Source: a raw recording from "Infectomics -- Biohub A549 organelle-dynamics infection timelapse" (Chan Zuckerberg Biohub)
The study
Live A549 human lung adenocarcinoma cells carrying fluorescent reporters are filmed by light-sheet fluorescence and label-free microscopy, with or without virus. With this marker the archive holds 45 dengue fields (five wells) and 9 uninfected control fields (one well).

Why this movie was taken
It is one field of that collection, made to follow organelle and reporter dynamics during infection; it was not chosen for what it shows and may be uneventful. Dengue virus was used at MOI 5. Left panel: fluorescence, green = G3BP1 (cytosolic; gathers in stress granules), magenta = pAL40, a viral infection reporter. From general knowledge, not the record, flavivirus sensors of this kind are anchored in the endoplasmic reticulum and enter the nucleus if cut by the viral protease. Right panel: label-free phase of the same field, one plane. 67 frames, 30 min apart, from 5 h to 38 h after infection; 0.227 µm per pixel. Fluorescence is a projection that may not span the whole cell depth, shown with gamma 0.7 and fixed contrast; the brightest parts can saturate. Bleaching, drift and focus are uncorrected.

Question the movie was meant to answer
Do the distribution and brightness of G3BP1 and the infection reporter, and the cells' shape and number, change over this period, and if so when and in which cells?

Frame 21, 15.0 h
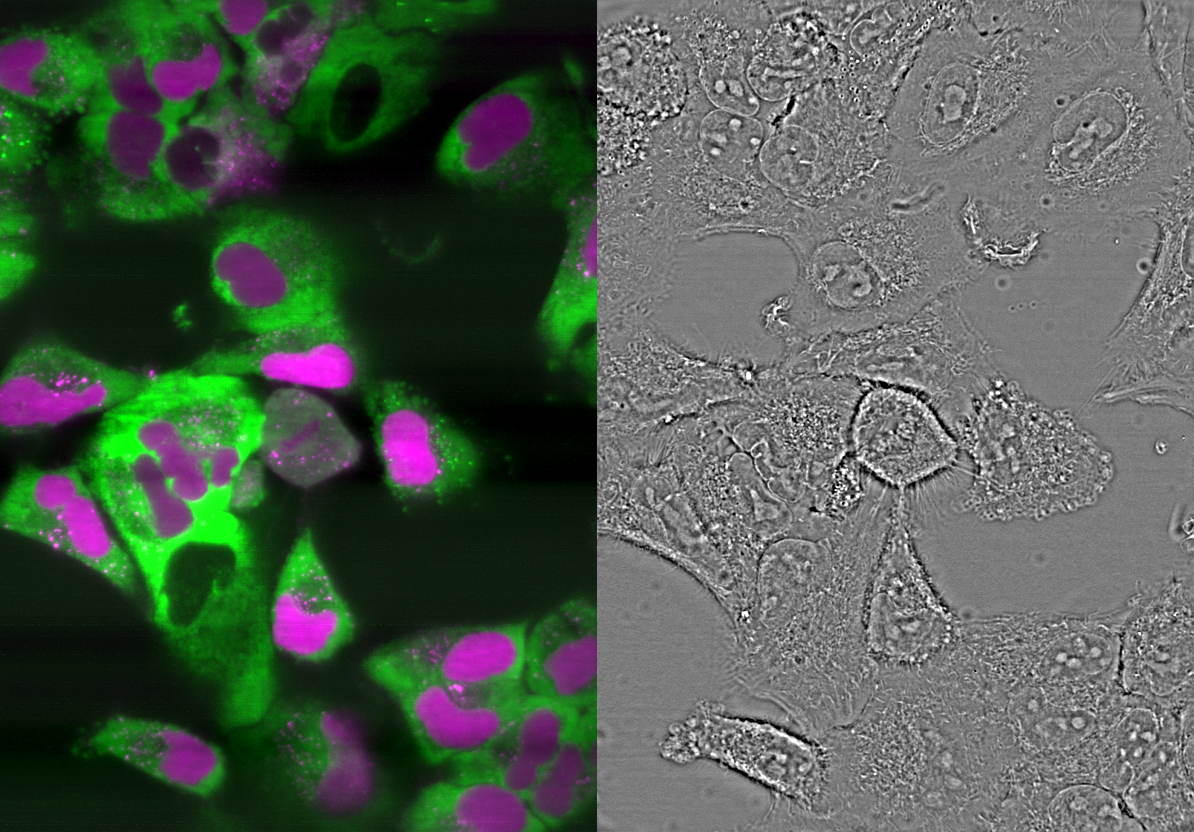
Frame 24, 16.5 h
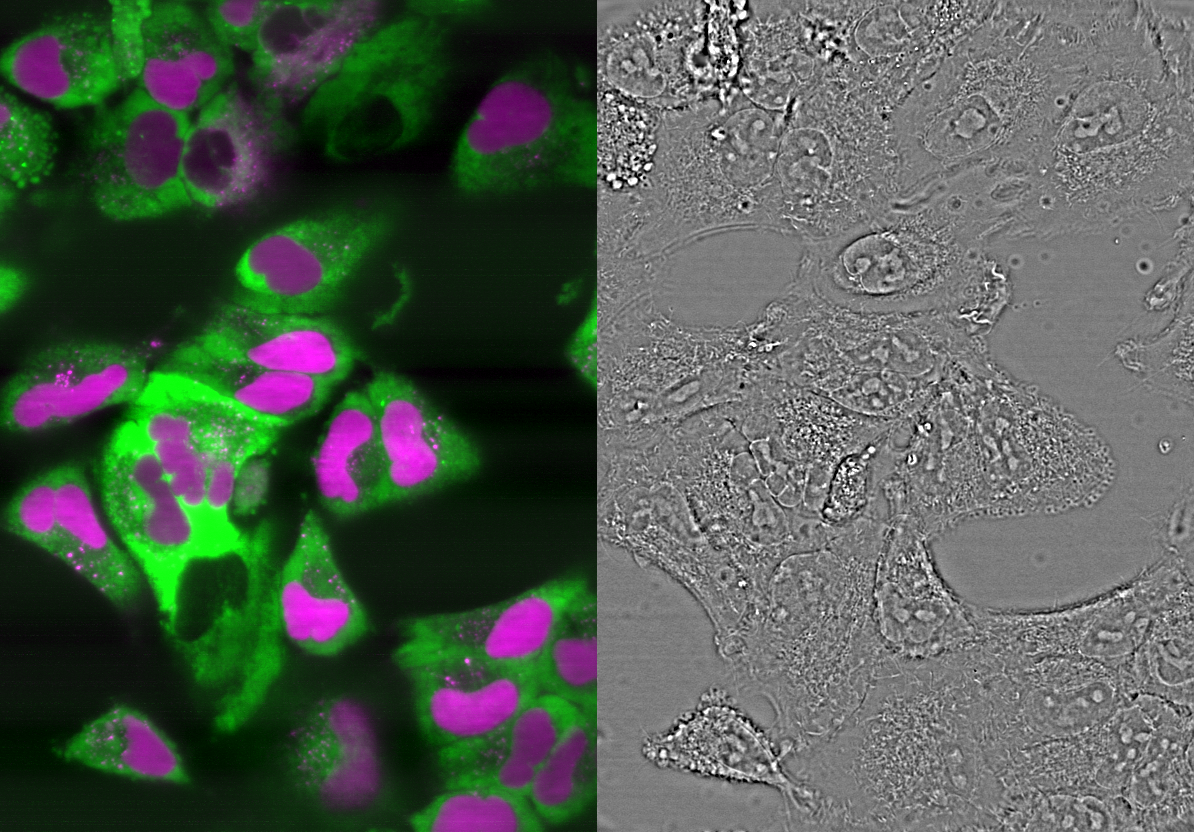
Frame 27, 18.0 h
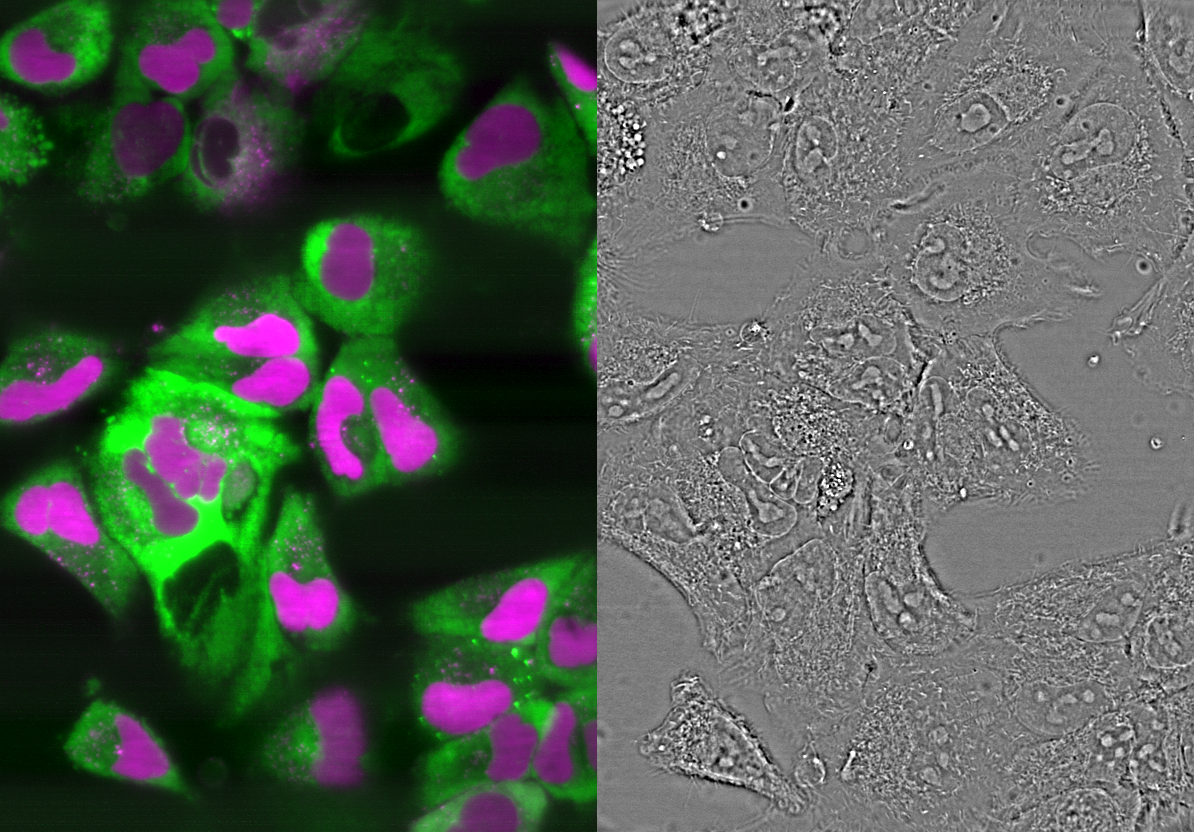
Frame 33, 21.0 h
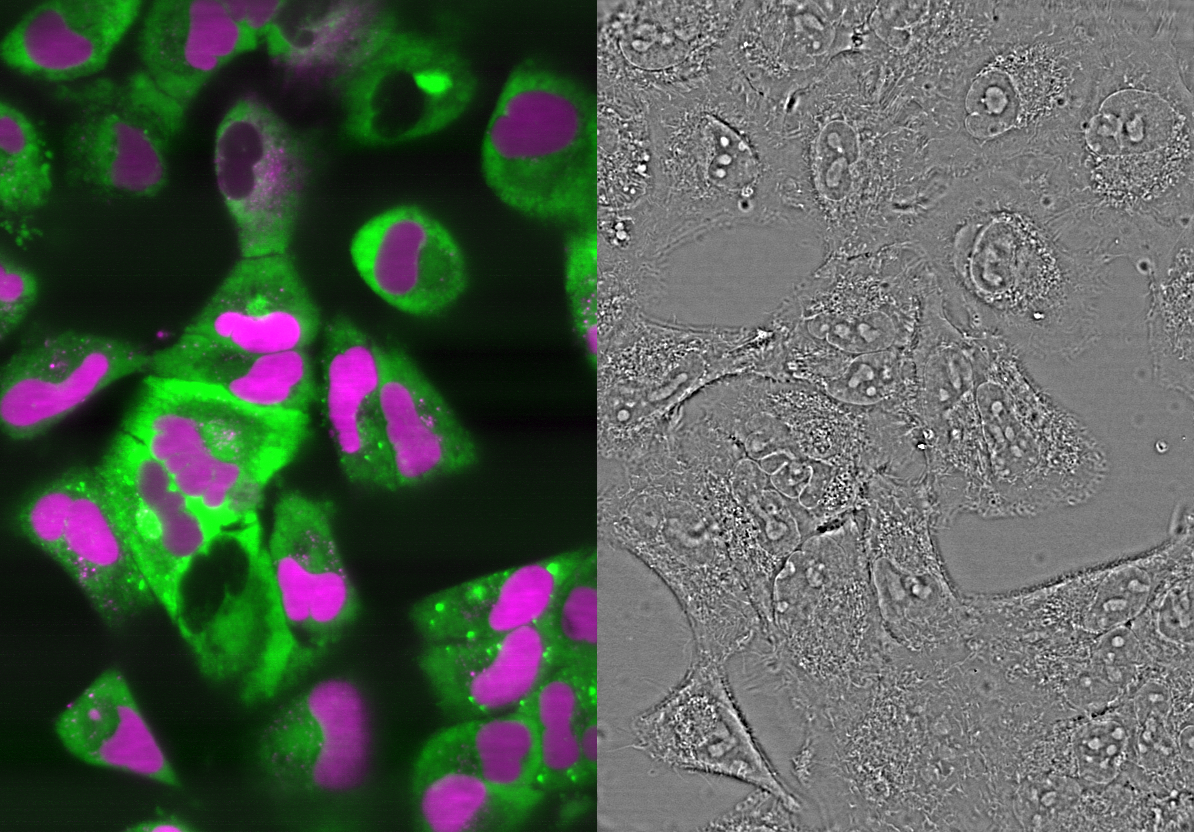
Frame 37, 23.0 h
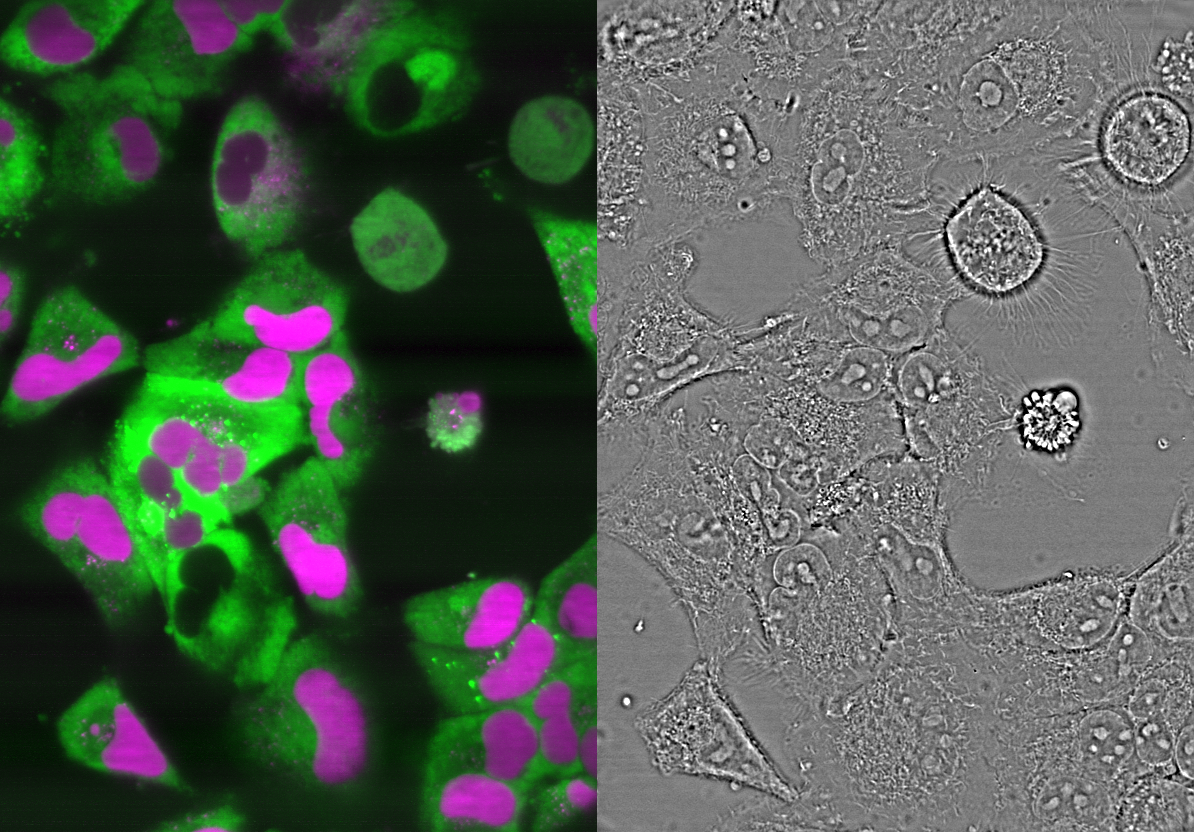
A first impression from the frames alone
Two high-haze cells convert pAL40 from cytoplasm to nucleus 15 h or more after their neighbours, suggesting a second wave. In the frames, these two cells keep strong cytoplasmic pAL40 haze beside a darker nucleus while neighbours filled between about 8.5 and 15 h. The first fills gradually from about 25 h and is very bright by 31 h; the top-edge cell follows at about 31-35 h. Neither visibly rounds, and the haze thins as the nucleus brightens. Substrate loss and product gain in the same interphase cell is the most direct cleavage-like signature in this film. A dengue cycle of roughly a day is established knowledge, so secondary infection by virus from the first wave is possible, but that is inference. High substrate load slowing visible conversion, or slow primary infection, would look similar.

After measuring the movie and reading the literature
Two sister cells show dengue signal hours late
In one dengue-infected field, two cells moved an infection sensor into their nuclei about 12 and 14.5 hours after the middle of six tracked neighbours; the two are sisters from one division, and whether they were infected late or merely slow is not settled.

Not tested, and needed for any second-wave claim: blocking re-infection, staining viral proteins, and a two-peak test of onset times across the collection. What follows is description plus inference.

In this field the sensor starts as an ER-like haze and ends in the nucleus. Six reliably tracked neighbours (of 16 attempted) cross 1.6 times their own nuclear baseline at about 8-12.5 h. The two named cells do not. The lower one has a dark nucleus to 19.5 h, begins to rise at 21-22.5 h and is nearly saturated at 35.5 h. The top-edge one rises from 25.5 h and is bright by 33.5-35.5 h. In both, the median haze falls while the nucleus brightens, as cleavage of a tethered sensor predicts. The lag is about 12 and 14.5 h, less than claimed.

The two are sisters: one hazy mother rounds at 5.5 h and gives two daughters with lobed or fragmented nuclei. They are one late lineage, which weakens them as evidence of a wave.

Late cells recur in 2 of 4 other dengue movies: one in A3 at about 25.5-27 h, one in B1 at about 28 h, none seen in B3 or B2. B1 is the weaker, with a wandering baseline and a division just before the clear rise. The one uninfected movie keeps dark nuclei to 38 h. In all, 4 cells in 3 lineages were unconverted at 19 h beside 84 detected converted nuclei. The A3 late cell's sister converts at about 14 h, so of two sister pairs one is concordant and one is not.

Two explanations remain about level. Release of infectious dengue from A549 is reported from about 16 h (PMC4697809); adding the 7-8 h of the fastest cells here predicts a second wave from about 23 h. Three of four late cells fit; the lower sister is slightly early. Against a distinct wave, filled-nucleus counts creep up between 17 and 25 h with no clean gap, which suits slow primary infection. High sensor load is less likely because the nuclear product stays flat, though the haze comparison covers only three cells and one early cell equals the late mother.

The projection could alter slopes: the steepest steps come near shifts in cell position, and the top cell lies at the image edge. It is unlikely to produce opposite changes in nucleus and cytoplasm, but no z-stack was available. Frame sampling in B2 and B3 could miss late cells.

The nearest paper, PMC9640912, already shows this kind of sensor and first-round timing. Only the few late cells and their lineages are left as new.

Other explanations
1. Slow or delayed primary infection (low dose, delayed entry or replication, residual inoculum): about 42%. For: lower sister early for a second wave; sisters start about 3 h apart; no clean gap in counts. Against: long flat baseline. Untested.
2. High sensor load hides conversion: about 6%. Against: the nuclear product itself stays flat. The haze test is weak: at 5 h one of two early-filling central cells was hazier than the late mother (85th percentile 116 v 67), the other equal (67); only three cells were measured before a script error.
3. Shared cell state after the abnormal-looking mitosis at 5.5 h: about 8%. For: both daughters late, 1 of 2 sister pairs followed from a 5-6 h division. Against: the other pair (A3) splits, one at about 14 h (by eye) and one at about 26 h. Other cells that divided filled on time.
4. Leakage, death, focus or depth change: about 4%. Against: not seen in the one uninfected movie; nucleus and cytoplasm change in opposite directions. A z-stack test could not be run.

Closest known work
NEAREST: PMC9640912 (opened, passages read): ER-anchored FlavER sensor in U2OS, dengue MOI 10; nuclear signal starts about 8 h, half-maximum about 14 h, 20-hour filming. Same sensor logic and first-round timing. Left as new: only the few later cells and their sister relations.
PMC12336820 (opened, passages read): same system; onset about 8 or 12 h depending on cleavage site, half-maximum 13 or 17 h; nothing on late cells in the passages read.
PMC4697809 (opened, passages read): live A549 with reporter dengue; RNA from about 8 h, release from about 16 h, second-round spread modelled. Same cell line; no protease sensor or sisters in the passages read.
PMC11854656 (not opened, abstract opening): rotavirus second-round infection near first cells.
PMC5697845 (not opened): another dengue NS3 nuclear-entry sensor.
PMC11347022 (not opened): vaccinia; start time varies with multiplicity of infection.

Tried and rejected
Automatic backward tracking of 16 nuclei: ten drifted, or could not be used for onset; six kept. This selection may favour isolated, early cells. The top cell's automatic track was loose, so hand positions are used.
Filled-nucleus counts merge touching nuclei, lose dead cells and include daughters; approximate only.
The 85th-percentile cytoplasm measure is contaminated for the top cell at 33.5-35.5 h. The initial-haze comparison stopped after three cells.
Whether the B1 late cell has an early sister could not be settled. No two-peak test over 45 fields was possible with five extra movies. Rounding was not checked in phase at every frame.

